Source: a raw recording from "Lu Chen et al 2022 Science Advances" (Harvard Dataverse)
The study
Six head-fixed mice were each recorded in six sessions (air, heat or von Frey stimuli to the face, whiskers full or removed) with a miniscope and a behaviour camera; other mice were recorded by fibre photometry. The authors' code scores stimuli, whisking and wiping.

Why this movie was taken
It is one session of that set, not chosen for what it shows. Awake C57 mouse c2h3, whiskers trimmed off, stands on a wheel; a hand-held 0.4 g von Frey filament pokes the whisker pad (under 1 s, every 20-30 s). Stimulus times were not deposited; the tool or a fingertip may enter the camera view. Left: local dF/F of synapsin-GCaMP6f in layer 2/3 barrel cortex (brighter = more calcium; black = each pixel's 30th percentile, white = +4.6%), smoothed, broad background changes subtracted; vessel outlines can come from motion or blood volume. Top right: raw fluorescence, half size. Bottom right: mouse camera. One-photon imaging, rigidly motion-corrected; 160 frames of 0.2 s (mean of 4 at 20 Hz), 117.0-149.0 s of a 19-min recording. Whisk cycles are not resolved; camera-brain sync is approximate, sub-second lags unreliable. Pixel size unknown.

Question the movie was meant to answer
Does local calcium in barrel cortex change during the excerpt, where, and does any change accompany a visible poke or movement of the mouse?

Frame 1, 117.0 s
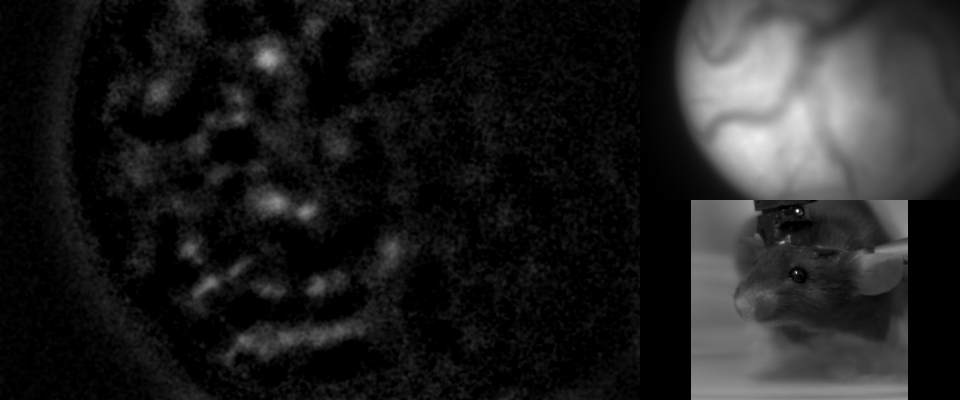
Layer 2/3 neurons of the barrel cortex receive touch signals from the face: trigeminal afferents in the follicles and skin relay through brainstem and thalamus, mostly to layer 4, which drives the cells imaged here. Spiking opens calcium channels, and GCaMP6f, expressed from the synapsin promoter, reports the calcium rise; it decays over hundreds of milliseconds, so a brief poke could outlast its contact. In other work these neurons fire sparsely, and whisking, locomotion and arousal also modulate them. Trimming removes the hair levers, but follicles and skin keep their innervation, so the filament tests what direct skin contact evokes in the cortex, and whether the mouse reacts by moving or wiping.

At present the cortex shows low, patchy activity without an evident stimulus. A few small foci, probably single neurons or small groups blurred by one-photon scatter, stand modestly above baseline, with no field-wide response. They lie in the half where raw fluorescence is strongest; the dim half looks silent, but weak expression or poor focus could hide activity there. The elongated band near one edge may be a vessel margin shifted by motion or blood volume. The mouse has its eye open, and no filament touches its visible pad, so these foci are probably ongoing activity.

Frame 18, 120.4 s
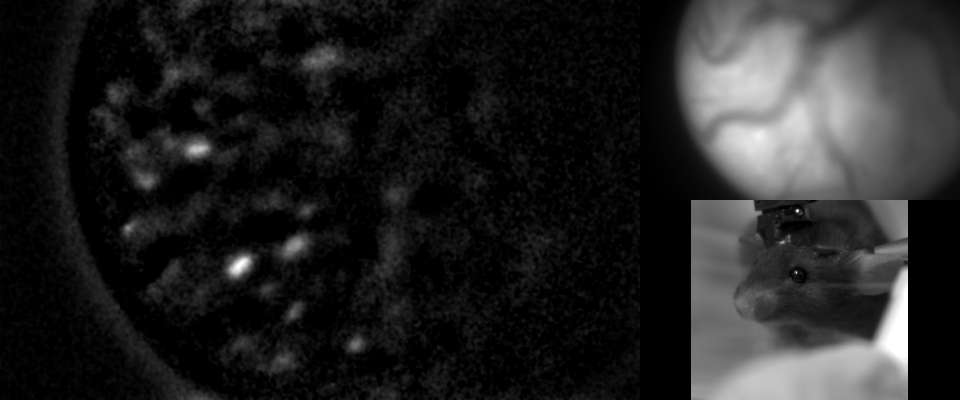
Different small groups of layer 2/3 neurons take turns being active, while the mouse shifts its trunk and limbs beneath its fixed head, probably stepping on the wheel. Around 118.2 s, curved bands brighten along the vessels and fade within about a second. This fits brain displacement or blood-volume change during the movement better than spiking, and supports the earlier caution about the edge band.

Compact foci behave more like cells: one near the lower edge of the bright half peaks at about 118.2-119.2 s and then fades, while another appears by 119.2 s and is strong at 119.8 and 120.4 s, as expected if repeated spiking outpaces calcium clearance.

By 120.4 s a hand and holder have entered, with a thin filament lying across the cheek, but no pad contact is clear. The strongest focus began rising before the hand was visible, so touch probably did not start it. Ongoing firing or movement-related input is likelier, and no field-wide response accompanies the approach.

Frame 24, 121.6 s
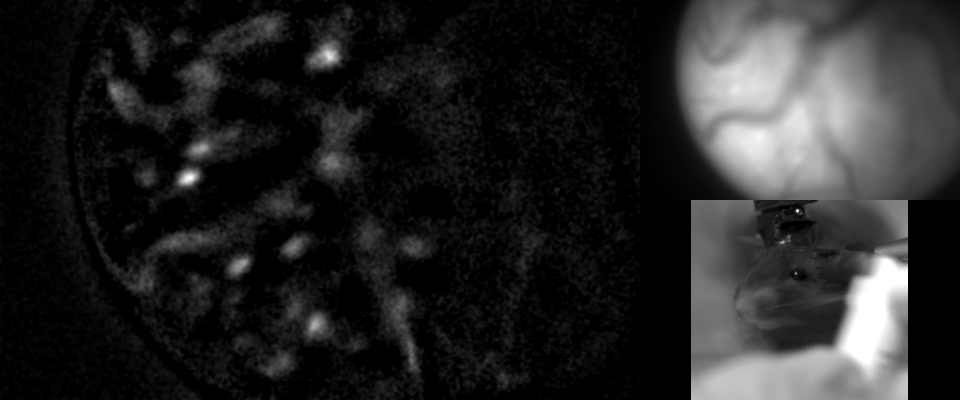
The filament now reaches the whisker pad, and the mouse reacts. Its tip meets the rear of the pad at about 121.0-121.4 s, though touch and overlap are hard to tell apart in this view. At 121.6 s the holder thrusts forward, the face blurs and the eye narrows, suggesting a flinch with a partial blink, a reflex that brainstem circuits can produce without cortex.

Layer 2/3 activity changes cell by cell. One group near the upper vessel brightens from 120.4 s and is strong by 120.8 s, before clear pad contact, so cheek contact, movement or ongoing firing could explain it. Two other foci strengthen until 121.6 s: one beside an already active focus from about 120.8 s, as the filament nears the pad, and one lower down from about 121.0-121.2 s. They are better candidates for touch-evoked spiking, while the earlier strongest focus fades.

At 121.6 s raw fluorescence also steps up across the whole field, by about 4% within 0.2 s and most toward the dim half. Such an abrupt, widespread rise could be diffuse calcium in many cells and their processes, driven by contact or the flinch, although brain movement may add to it. The elongated bands along vessels appear together with this rise, so they are not secure firing.

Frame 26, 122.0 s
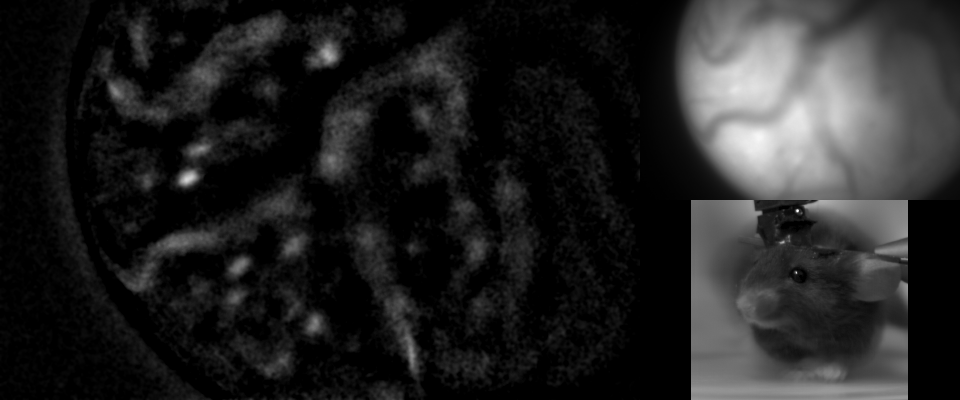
The mouse gathers its body beneath the fixed head as the poke ends, a whole-body reaction that goes beyond the flinch. At 121.8 s the filament still faintly crosses the cheek and a pale blur, probably a raised forepaw, sits under the jaw. By 122.0 s the hand has gone, the eye is wide open and a paw is low on the wheel. No paw stroke over the pad is visible, so this is not a clear wipe.

The cortex changes diffusely rather than through more compact foci. Raw fluorescence climbs further at 121.8 s, to about 10% above its 121.4 s level in the dim half but only about 3% in the upper bright half, and it is still high at 122.0 s. The vessel outlines stay in register, so a large brain shift is unlikely; calcium summed from out-of-focus cells and their dendrites and axons is the likelier source, with flinch-related motion as a possible contributor. The broad bands that spread along vessels and across the dim half within 0.2 s are probably the structured remainder of this rise after the broad background is subtracted, so weak spots among them cannot be confidently called neurons.

Most compact foci dim meanwhile, including the upper one and those in the lower bright half, consistent with spiking slowing while calcium clears. The brightest of the close pair stays active, and only a faint new focus joins near the lower group.

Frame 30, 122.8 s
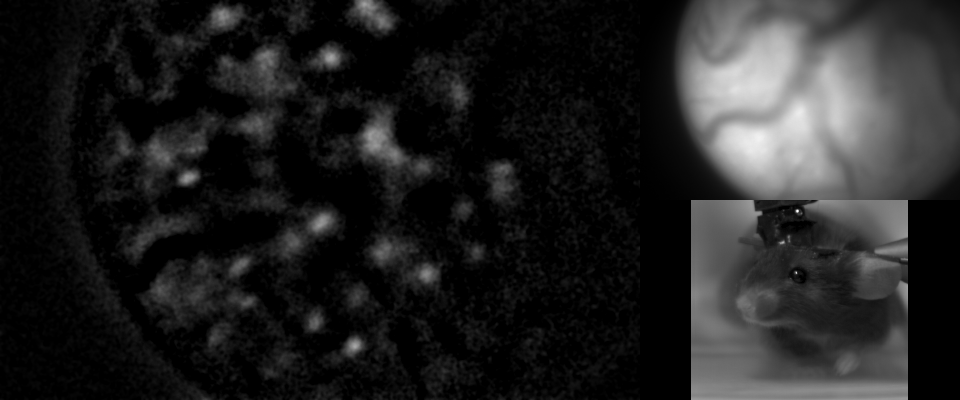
More compact layer 2/3 groups become active after the filament has gone, while the diffuse rise subsides and the mouse keeps moving. Its trunk extends by 122.4-122.6 s, then gathers again with a pale paw off the wheel at 122.8 s, probably stepping; no paw stroke reaches the pad.

Raw fluorescence in the dim half falls from about 9% above its pre-flinch level at 122.2 s to about 4% at 122.8 s, a decay compatible with calcium clearance. The vessel-following bands largely fade with it by 122.6 s, leaving compact foci whose timing differs. Two near the dim half peak at about 122.2-122.4 s and then weaken, another at the dim half's edge appears at 122.4 s, a broader group beside the central vessel builds from 122.4 s, and others near the middle and lower edge emerge by 122.6 s. The survivor of the close pair slowly dims, as expected if its spiking has slowed, while the upper focus persists.

Because this recruitment of compact foci is staggered and starts after contact, movement-related input or arousal probably contributes, though a late touch-evoked component cannot be excluded. Patches beside the newly dark lower vessel may owe their contrast to the vessel.

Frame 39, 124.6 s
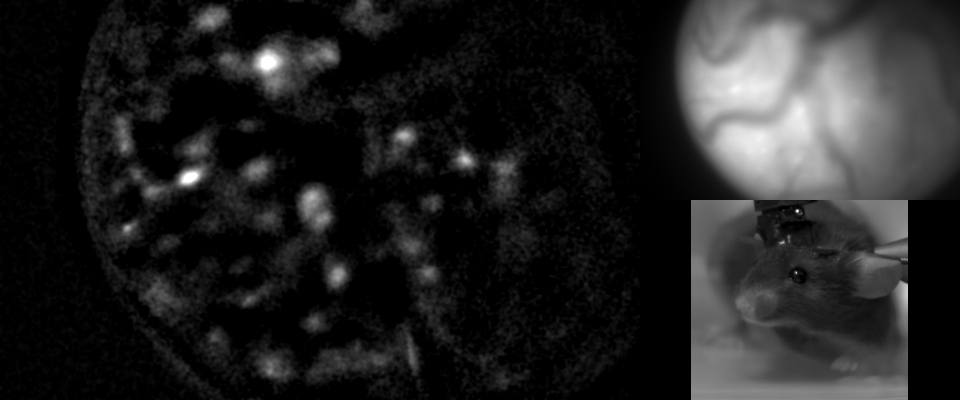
Layer 2/3 firing passes to a partly new set of cells about two to three seconds after contact, too late for the brief poke alone to explain easily. Within a diffuse patch near the upper vessel, a compact focus emerges at 123.8 s and strengthens through 124.6 s. The survivor of the close pair, a touch candidate that had dimmed to less than half its peak by 123.6 s, rises again from 123.8 s and by 124.6 s exceeds its brightness at the poke. Such renewed growth implies fresh spiking rather than lingering calcium, and shows that this site does not need contact. The focus beside the central vessel gains a close neighbour by 123.8 s that later rivals it, two compact foci appear in the dim half at 124.2-124.6 s, and a spot near the lower edge fades.

No filament returns, but the mouse keeps shifting its trunk and forepaws, so locomotor or arousal input is a plausible driver, alongside ongoing activity.

The vessel tree stands out darker and wider at 123.4-124.0 s, most at about two seconds after the flinch, then loses contrast. This course suggests increased blood volume absorbing fluorescence after the activity or movement. The broad group beside the central vessel fades with these borders, so part of it may not have been neuronal.

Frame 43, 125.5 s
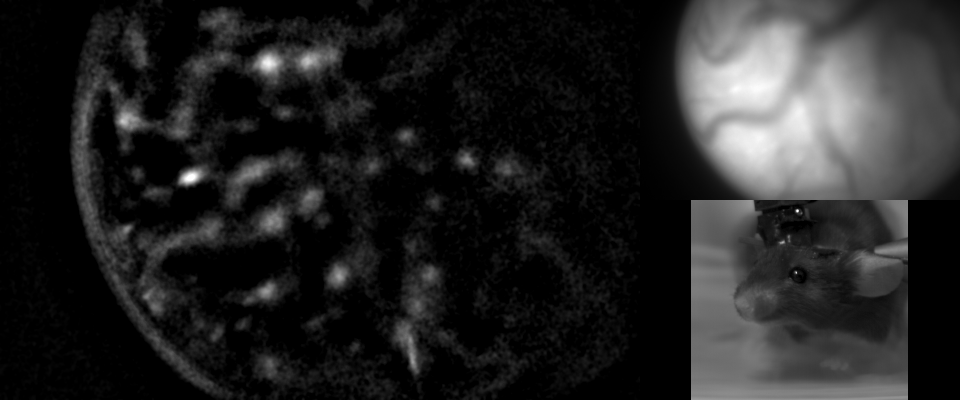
Many layer 2/3 groups are quietening while the mouse keeps moving its trunk, so continued locomotion does not keep every recently active cell firing. The close pair beside the central vessel and the foci toward the dim half weaken over several tenths of a second, consistent with reduced spiking and calcium clearance. The compact focus near the field margin stays strong throughout and the upper one dims only late, suggesting that some cells are still spiking, or that their spiking stopped only recently.

From 125.1 s, curved bands and the field rim brighten together, most clearly at 125.5 s, while raw fluorescence rises across the whole field and the vessels become paler and narrower than at 123.6 s. Falling blood volume would do both, whereas lost focus would make the vessels look wider; displacement of the brain, seen at the rim, is probably small. Part of the rise could also be diffuse calcium. Patches that brighten along these bands, including the one next to the upper focus, are therefore not secure evidence of new firing. The filament remains absent and the eye open, with no wipe visible.

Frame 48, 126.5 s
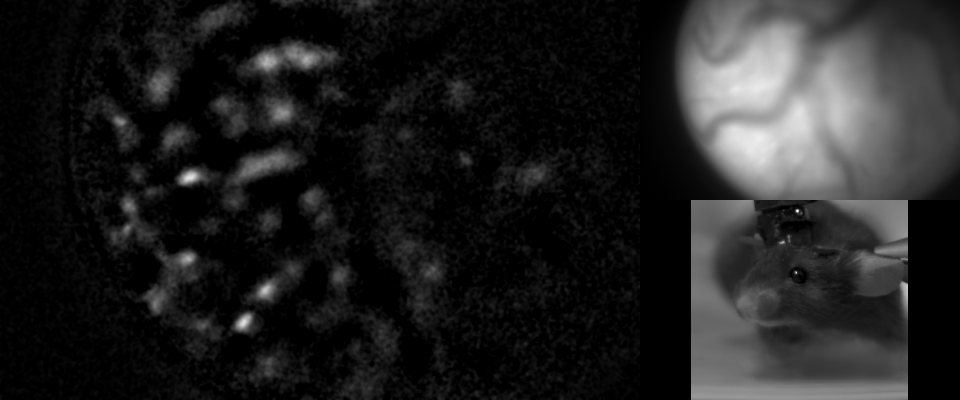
Layer 2/3 firing shifts again, to cells near the lower edge of the bright half, about five seconds after the poke and with no filament in view. One compact focus there emerges by 125.9 s and climbs through 126.5 s, while its neighbour strengthens alongside it. Between them and the field margin, another focus appears at 126.1 s and grows steeply through 126.5 s. All three brighten as the rim and most vessel bands fade, so local spiking is likelier than a vascular or motion effect. A rise lasting several tenths of a second suggests repeated spikes. The focus near the field margin stays strong, probably through continued firing, whereas the upper focus and those toward the dim half weaken.

Softer spots near the upper vessels become distinct at 126.1-126.5 s, but the retreating bands may simply have unmasked them. One elongated patch outlasts the rim brightening, so it could include neuronal signal as well as a vessel margin.

The mouse's trunk swings across behind its fixed head, probably during stepping. Movement or arousal could bias which cells fire, but ongoing activity remains an alternative.

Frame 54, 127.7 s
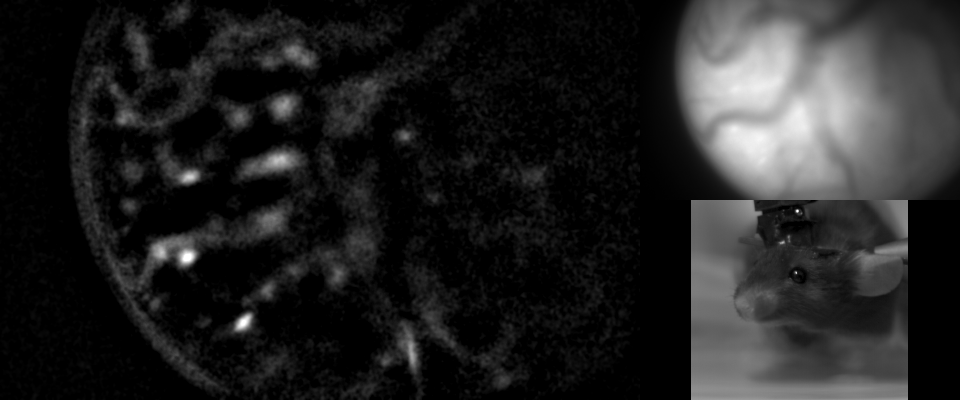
Layer 2/3 activity becomes concentrated in a few persistently active groups, about six seconds after the poke and with no filament in view. Between the field-margin focus and the lower-edge focus, the recently appeared cell or group keeps brightening to about 127.3 s and stays strong, with a fainter close neighbour appearing beside it. The lower-edge focus also stays bright while its own neighbour fades. Because these rises begin before the vessel bands return, renewed spiking is the likelier cause. Two foci below the upper vessel sharpen by 127.1-127.3 s, then partly dim.

From 127.3 s the rim and vessels brighten, strongest at 127.7 s, again with a rise in raw fluorescence across the field and with the vessels paler and slightly narrower. The mouse steps steadily throughout, so the recurrence about two seconds after the last one fits fluctuating blood volume better than any single trunk movement, with a small brain shift at the rim. The streak on the lower vessel and the late spot near the dim half are therefore not secure firing. The elongated patch persists while the rim both darkens and brightens, making a neuronal contribution more plausible, though its late gain may be vascular.

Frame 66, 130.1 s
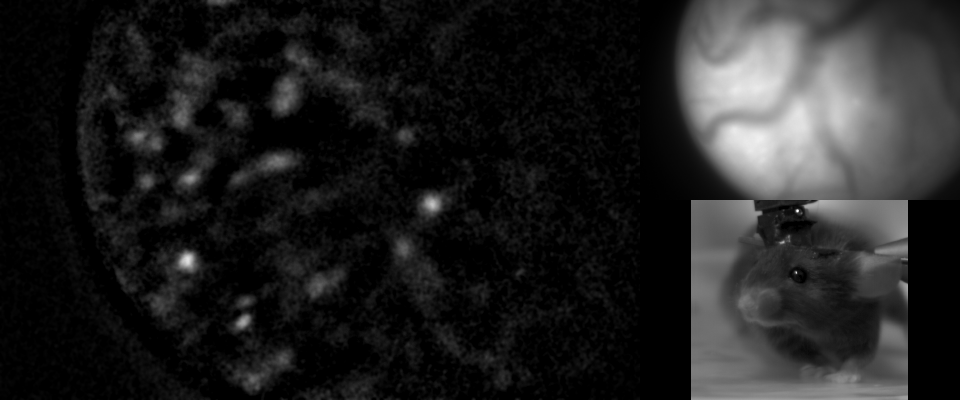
Layer 2/3 activity partly quietens, then a cell or small group near the dim half fires in what look like two bouts. That focus appears by 128.1 s among bright vessel bands but outlasts them; it weakens around 129.3 s, then rises again to its strongest at 130.1 s, so renewed spiking is the likeliest cause. A fainter spot next to it at 130.1 s is too new to judge.

The field-margin focus dims early, while the group between it and the lower edge stays strong until about 129.3 s before declining, as expected if sustained spiking slows. The lower-edge focus gains a close neighbour by 128.5 s, and both then fade.

The vessel streak vanishes by 128.5 s with the bands as the vessels darken again, so it was probably vascular rather than neuronal. The elongated patch persists through rim reversal but slowly thins, so its source remains mixed.

The mouse steps, then gathers its trunk and forepaws beneath its head by 130.1 s. With no filament on the pad, movement-related input or ongoing activity could explain the second bout.

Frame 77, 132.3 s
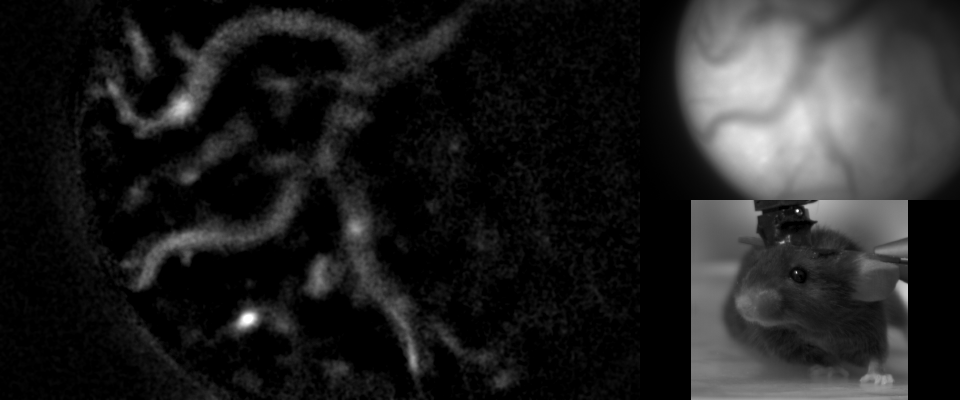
Layer 2/3 firing narrows to a strongly active group near the lower edge as the mouse settles. The lower-edge focus, active since it began stepping-time firing several seconds earlier, climbs again from 130.5 s and stays very bright from 131.5 to 132.3 s, probably through repeated spiking that outpaces calcium clearance. A group nearby in the lower bright half rises by 130.5-130.9 s, then broadens and dims. The bouting focus by the dim half and the group between margin and lower edge fade, as expected when spiking slows.

The mouse holds nearly the same posture from 130.9 s, the only standstill so far, with no filament in view, so neither touch nor ongoing stepping readily explains the sustained focus.

From 131.9 s the vessel tree brightens across its full width, more strongly by 132.3 s, as the vessels become paler and narrower. With the body quiet, falling blood volume after movement, which would absorb less light, is a plausible cause; lost focus would instead make the vessels look wider. Similar brightening occurred during stepping, so stillness is not required. Bright spots on these vessels are not secure firing.

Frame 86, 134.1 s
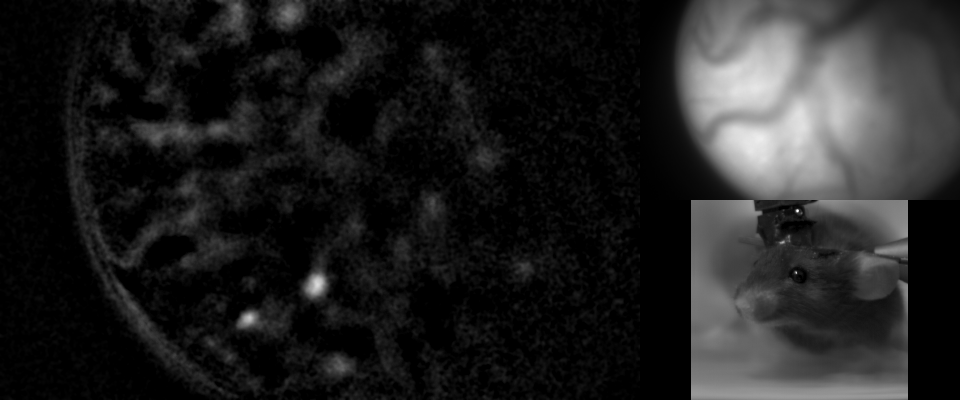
The mouse starts moving again, and layer 2/3 firing shifts from one strong group toward several. Its paw and trunk shift from 132.9 s, and by 133.5-134.1 s the trunk has swung behind the fixed head. In the lower bright half, within or beside the group that had dimmed, a compact focus emerges by 133.5 s and overtakes the slowly fading lower-edge focus by 133.9 s. A weaker focus appears nearer the lower edge, and a faint one persists in the dim half. With no filament in view, movement-related or arousal input is plausible, though one such pairing cannot exclude ongoing activity.

The bright vessel tree fades from 133.1 s and is nearly gone by 133.9 s. Blood volume rising again as movement resumes could explain this, but the fade follows movement so closely that a focus change may contribute. The rim's double edge at 133.9-134.1 s indicates displacement, so the soft patches and band near the upper vessels are not secure firing.

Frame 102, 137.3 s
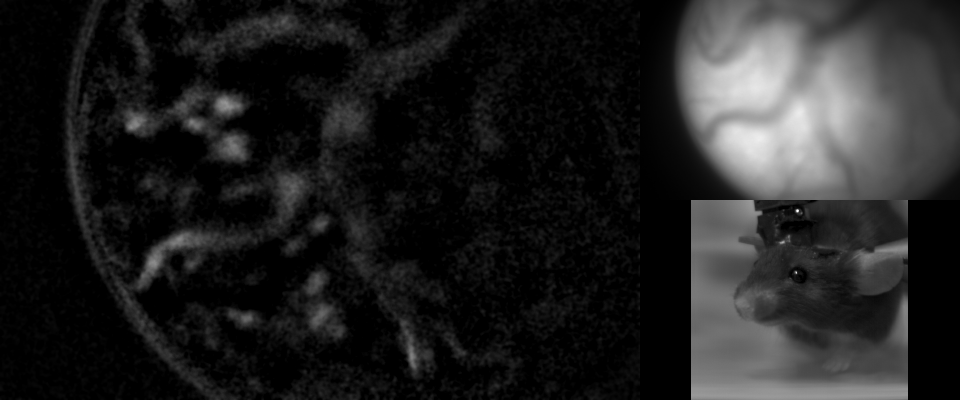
Layer 2/3 firing moves to a new cluster between the upper vessels, while the strong lower focus fades as its spiking slows. There, diffuse bands give way to two compact foci by 135.7 s and a third by 136.3 s. All three outlast the vessels' change from dark to bright, so neuronal firing is likely. Another focus near the margin is clear only at 137.3 s. A pair beside the central vessel peaks at about 134.7-135.1 s, then weakens, and the lower group shifts to a broader neighbour.

The vessel tree darkens and widens by 134.7 s and is darkest at about 135.2 s, roughly two seconds after stepping resumed, a delay like that after the first flinch. Blood volume rising through dilation fits this: locomotion drives robust dilation of cortical arteries in awake mice (PMC7556878). The tree is bright again by 137.3 s although the mouse is still stepping, so the later brightening does not need rest; small displacement at the rim may contribute. Patches that follow the vessels remain insecure.

No filament touches the pad, so movement, arousal or ongoing activity could explain the new cluster.

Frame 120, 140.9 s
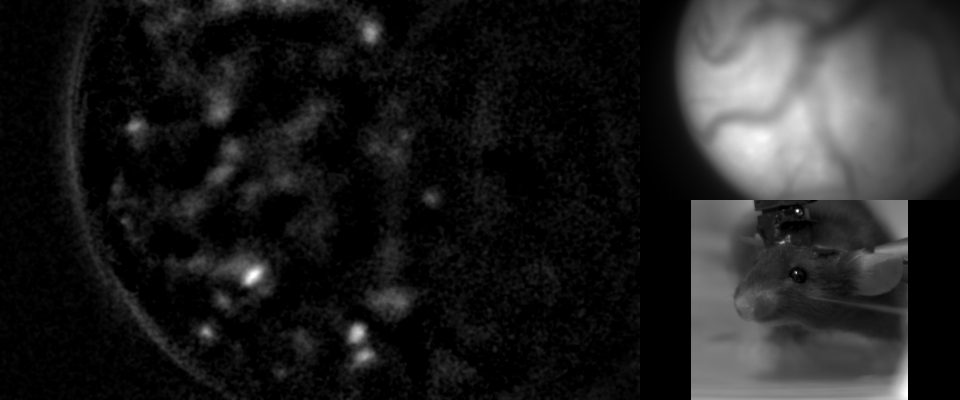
Layer 2/3 firing builds in several separate groups as a second poke approaches. The edge of the hand enters by 139.3 s, the filament lies across the cheek from 140.1 s and points toward the rear of the pad by 140.9 s, though firm pad contact is unclear. The mouse's eye stays open, with no flinch or wipe.

The strongest focus, in the lower bright half, is faint at 139.7 s, before the filament is visible on the face, then climbs through 140.9 s. Touch therefore probably did not start it, but could have added spikes. A focus by the upper vessel is already rising at 139.9 s and is equally unlikely to have been started by touch. A lower pair becomes clear only at 140.3 s, making it a better touch candidate; the trunk's swing by 140.9 s is a competing cause. Earlier, one group beyond the central vessel peaks around 138.9-139.1 s and fades, while the upper cluster thins to a close pair.

The vessel tree stays bright until 139.7 s, then largely fades by 140.9 s. Rising blood volume could contribute, as could displacement or focus shift, so the soft patches left behind are not secure firing.

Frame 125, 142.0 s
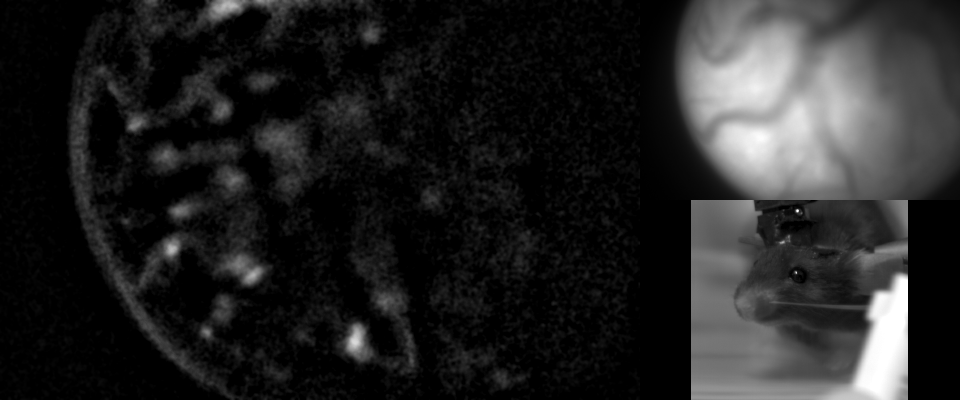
Layer 2/3 does not respond as a whole while the filament advances from the cheek to the rear of the whisker pad; active groups change over instead. The tip seems to reach the pad by 141.8-142.0 s, although overlap could mimic contact. The mouse's eye stays open and it keeps stepping, without the flinch seen at the first poke.

The strongest lower focus dims steadily, and the focus by the upper vessel also weakens, so neither follows the filament's advance. One member of the lower pair brightens until about 141.8 s as the other fades, probably because its cells are still spiking. Toward the field margin, two foci become compact at about 141.4-141.6 s and then strengthen. They precede clear pad contact, so cheek touch or stepping could drive them.

From 141.8 s the rim and vessel margins brighten together as raw fluorescence rises gently across the field, the pattern already seen without a poke. Lower blood volume and a small brain shift could both contribute. The broad central patch and streaks emerging then are not secure firing.

